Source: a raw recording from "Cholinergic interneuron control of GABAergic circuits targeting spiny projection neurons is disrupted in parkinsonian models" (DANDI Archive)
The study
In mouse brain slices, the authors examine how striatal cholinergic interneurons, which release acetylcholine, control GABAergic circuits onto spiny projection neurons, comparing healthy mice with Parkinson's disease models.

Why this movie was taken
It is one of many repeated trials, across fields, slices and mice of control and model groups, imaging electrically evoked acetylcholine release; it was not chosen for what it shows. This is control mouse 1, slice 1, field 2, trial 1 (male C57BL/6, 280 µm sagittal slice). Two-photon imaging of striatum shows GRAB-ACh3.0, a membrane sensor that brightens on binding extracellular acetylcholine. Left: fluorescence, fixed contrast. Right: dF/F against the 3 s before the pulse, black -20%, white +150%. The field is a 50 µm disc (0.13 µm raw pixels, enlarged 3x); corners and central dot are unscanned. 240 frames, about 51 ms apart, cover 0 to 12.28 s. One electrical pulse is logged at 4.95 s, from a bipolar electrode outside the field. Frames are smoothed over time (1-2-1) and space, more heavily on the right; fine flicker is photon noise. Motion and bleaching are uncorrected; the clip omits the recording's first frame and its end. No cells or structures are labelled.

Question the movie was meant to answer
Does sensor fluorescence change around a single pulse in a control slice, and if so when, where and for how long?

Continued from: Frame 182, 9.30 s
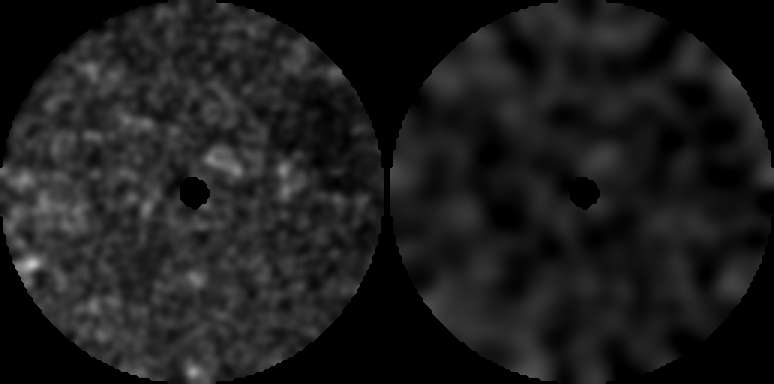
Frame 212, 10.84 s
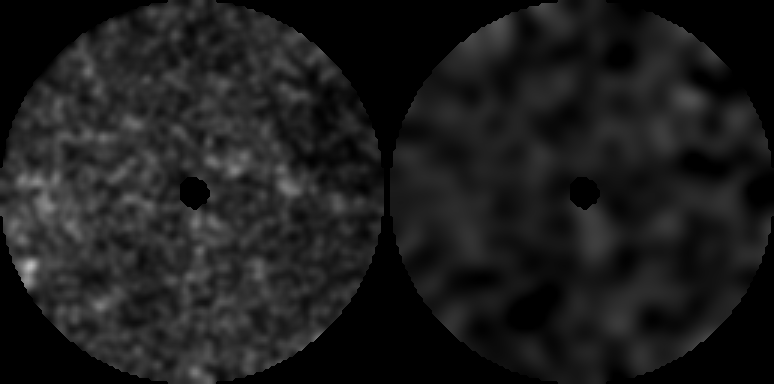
The striatal patch stays at rest from about 4.35 to 5.9 s after the pulse, with no acetylcholine transient standing clear of the noise. The brightening of sensor-rich membrane beside the centre at 9.30 s is gone a quarter second later, so it did not persist as a release event should. A compact dF/F rise bordering the sensor-poor zone at 9.56 s is just as brief. A rim patch near that zone is raised at both 10.33 and 10.58 s, then gives way to a dark patch by 10.84 s; low baseline there makes noise likelier than local release.

The general level remains close to the pre-pulse baseline, so any lasting change in cholinergic tone, or loss of sensor signal through bleaching, must be small. The streaks and sensor-poor zone hold their places. The edge spot dims at 10.84 s, as it did at 7.76 s before recovering, so this is probably noise or slight focus change again.

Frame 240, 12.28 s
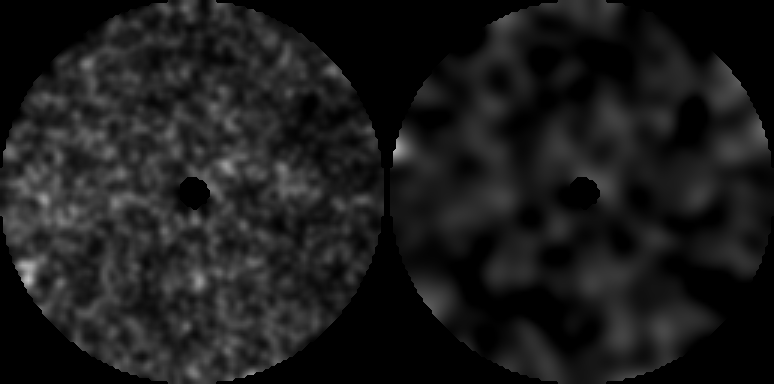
The striatal patch ends the clip at rest: from about 5.9 to 7.3 s after the pulse, no acetylcholine transient stands clear of the noise. Average dF/F has sunk slowly to about 4% below the pre-pulse reference, a gradual drift that bleaching would explain, so it is not good evidence of falling cholinergic tone. Small dF/F rises near the sensor-poor zone shift place between sampled moments. The stronger mix of bright and dark patches at 12.28 s has no common direction; as this is the last frame, it probably had less temporal averaging, so it suggests neither release nor falling tone. The edge spot is bright again by 11.10 s, so its dimming at 10.84 s was not lasting.

In this control trial, one pulse therefore evoked one field-wide acetylcholine transient, cresting within about 0.1 s, halving in about 0.2 s and losing about nine tenths of its crest by 0.7 s, with a weak tail to about 1.2 s or slightly longer. Near-synchronous release from many cholinergic varicosities, then clearance by acetylcholinesterase and diffusion as seen through the sensor, remains the best explanation. The signal cannot show how GABAergic circuits responded, and one trial cannot show how reproducible the release is.

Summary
Cholinergic interneuron axons branch densely through the striatum and release acetylcholine, which acetylcholinesterase normally breaks down quickly. GRAB-ACh3.0 reports the acetylcholine reaching sensor-bearing membrane. Before the pulse this control patch was mostly quiet: the average signal sank slowly by about 10 percentage points over 5 s, probably from bleaching, and rose once by 4-5 points at about 0.4-0.6 s, perhaps a small spontaneous release. A rise at 4.88 s, pulled slightly early by temporal smoothing, became strong and field-wide at 4.93-4.98 s. The average crested at about 95% dF/F near 5.04 s, as expected if one pulse made many varicosities release almost together.

The signal was falling by 5.09 s, had lost half its crest by about 5.24 s and nine tenths by about 5.65 s. A weak shelf near 6% lasted until about 6.1 s, and the average was close to its pre-pulse level from about 6.2-7 s. Enzymatic breakdown and diffusion probably cleared free acetylcholine, with sensor unbinding adding to the visible tail. In striatal slices, blocking acetylcholinesterase lengthens this sensor's decay (PMC13449880), so unbinding alone does not set the pace. No clear second wave or sustained undershoot stood out through 12.28 s. Streaks of sensor-rich membrane brightened and dimmed in place, so drift is an unlikely cause.

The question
Yes: sensor fluorescence rises around the logged 4.95 s pulse, across nearly the whole 50 µm field. The fast rise is at 4.93-4.98 s, the crest near 5.04 s, and the half-decay takes about 0.2 s. The main response lasts about 0.6-0.7 s, with a weak tail to about 1.2 s or slightly longer. The earlier and later frames are the quiet comparison, with slow signal loss running through them.

The movie answers clearly that there is a change, and answers its timing and extent well. It answers only partly on exact onset, endpoint and local differences, which smoothing, scan order, bleaching and noise blur; the sensor-poor zone is unreliable. Three other control trials also crest near 5.04 s, at about 66-80%, but their decays differ. One trial without blockers cannot establish the release mechanism or an effect on GABAergic circuits.

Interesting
1. The rise fills the field within two or three frames. The centre leads the rim by about 45 ms, but three other control trials show the same lead, so it is probably scan order rather than spread of transmitter. Densely distributed varicosities firing together fit better than a few sources feeding the patch by diffusion. Moderately sure. Test with faster line scans, and with tetrodotoxin to block axonal spikes.

2. Decay speed may carry biology. This field halved in about 0.2 s, whereas a field in another slice of the same mouse took about 0.5 s with the same sensor. Clearance, diffusion or prolonged release could differ between sites. Moderately sure that unbinding alone cannot explain it, unsure of the cause. Test by repeating trials per field with an acetylcholinesterase inhibitor.

3. A small rise, lasting five or six frames, occurs without any logged stimulus, at about 0.4-0.6 s. It is uneven across the field, so spontaneous cholinergic firing is possible, but focus or laser fluctuation remains open. Low confidence. Test with longer baselines, tetrodotoxin and simultaneous interneuron recordings.

